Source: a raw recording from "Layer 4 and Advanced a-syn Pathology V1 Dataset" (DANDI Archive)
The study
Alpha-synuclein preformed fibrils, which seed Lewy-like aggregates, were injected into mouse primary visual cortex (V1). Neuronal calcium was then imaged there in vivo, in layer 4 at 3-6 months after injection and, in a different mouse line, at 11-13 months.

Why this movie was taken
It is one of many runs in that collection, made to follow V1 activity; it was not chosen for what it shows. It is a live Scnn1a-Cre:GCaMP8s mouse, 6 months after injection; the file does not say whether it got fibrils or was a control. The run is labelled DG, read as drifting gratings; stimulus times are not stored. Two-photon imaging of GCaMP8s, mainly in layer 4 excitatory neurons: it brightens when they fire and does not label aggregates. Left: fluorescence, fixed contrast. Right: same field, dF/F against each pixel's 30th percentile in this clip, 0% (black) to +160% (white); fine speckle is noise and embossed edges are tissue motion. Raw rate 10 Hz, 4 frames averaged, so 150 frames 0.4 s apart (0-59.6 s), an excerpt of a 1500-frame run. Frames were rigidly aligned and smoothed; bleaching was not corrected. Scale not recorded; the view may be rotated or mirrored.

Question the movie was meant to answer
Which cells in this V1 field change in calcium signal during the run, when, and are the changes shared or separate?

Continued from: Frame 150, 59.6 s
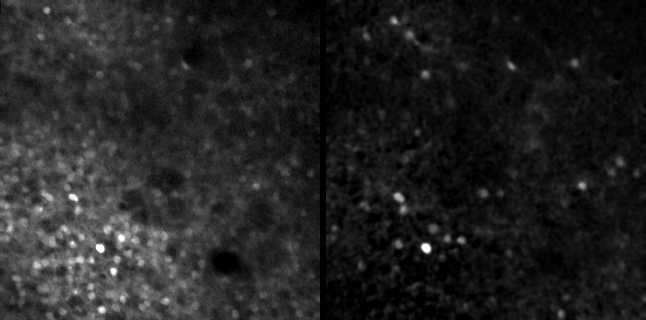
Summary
Layer 4 excitatory neurons receive thalamic visual input and excite one another, while local inhibition, unlabelled here, normally keeps responses selective. Spikes admit calcium, which GCaMP8s reports. Over 59.6 s, small sets of neurons fired on staggered schedules while most cells stayed quiet. A touching pair stayed bright to about 8 s, wound down, and was active again from about 14 to 22 s. At 11.2 s several separated somata and the neuropil brightened within 0.4 s, then narrowed to a few strong cells. Between about 22 and 24.4 s the pattern of silent cells changed across the field, so the imaged plane probably shifted, and part of the turnover around then may be focus. After it had settled, three crowded-region neurons jumped together at 26.0 to 26.4 s. They were re-driven with new partners in abrupt steps at 32.4 and 34.0 s, faded, and partly revived at 38.0 s. The deepest of the three stayed bright to the end; its dip at 41.2 to 41.6 s coincided with a brief return of the earlier plane. The last 10 s brought more turnover and a final shared rise that the clip cuts off.

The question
The movie answers this partly. It shows clearly that particular neurons change and that most changes are separate: different somata are active at 0.0, 13.6, 25.6 and 59.6 s, and touching neighbours exchange dominance around 51.2 and 58.0 s. Shared episodes also occur: at 11.2, 32.4, 34.0, 38.0 and 59.6 s, 7 or 8 of 78 measured somata jumped within the same 0.4 s, more than is usual when their timings are shuffled. Abrupt background drops (10.0, 20.4, 55.6 s) scale dim and bright tissue alike and are probably light level, not silencing. The exchange of cells at 41.6 s is probably largely a change of plane. The frames cannot show which changes gratings caused, since stimulus times are missing, or whether fibrils altered activity, since treatment is unknown and other runs in the collection carry no group label either.

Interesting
1. The deepest neuron stays bright for about 34 s, to the end of the clip, while its partners come and go. A spontaneous run from the same mouse holds a cell above 30% dF/F for 22 s, so long signals are not unique to this run. It could be sustained firing, hyperexcitability or slow calcium clearance. I am confident of the prolonged signal, not its cause. Unsaturated traces from the full run, targeted electrical recording and later staining for phosphorylated alpha-synuclein would help.

2. The same stacked pair near the lower edge is bright at about 1 to 9 s, 14 to 23 s and 40 to 42 s. This could reflect a reused local ensemble, but its signal follows the slow depth-like changes in the tissue, and its last return falls exactly when the earlier plane comes back. Its members also change unequally, so optical spill is not the whole story. My confidence in true reuse at 41 s is low. Volumetric imaging or a calcium-independent second label would separate firing from focus.

3. An elongated cell or process along a small vessel's wall brightens repeatedly, including at 35.6, 55.2 and 59.6 s, and tends to do so when the tissue position shifts. It could be a neuron, a vessel-associated cell with unintended expression, or tissue displaced by the vessel. I am unsure which. A z-stack, vascular dye and cell-type staining would distinguish them.

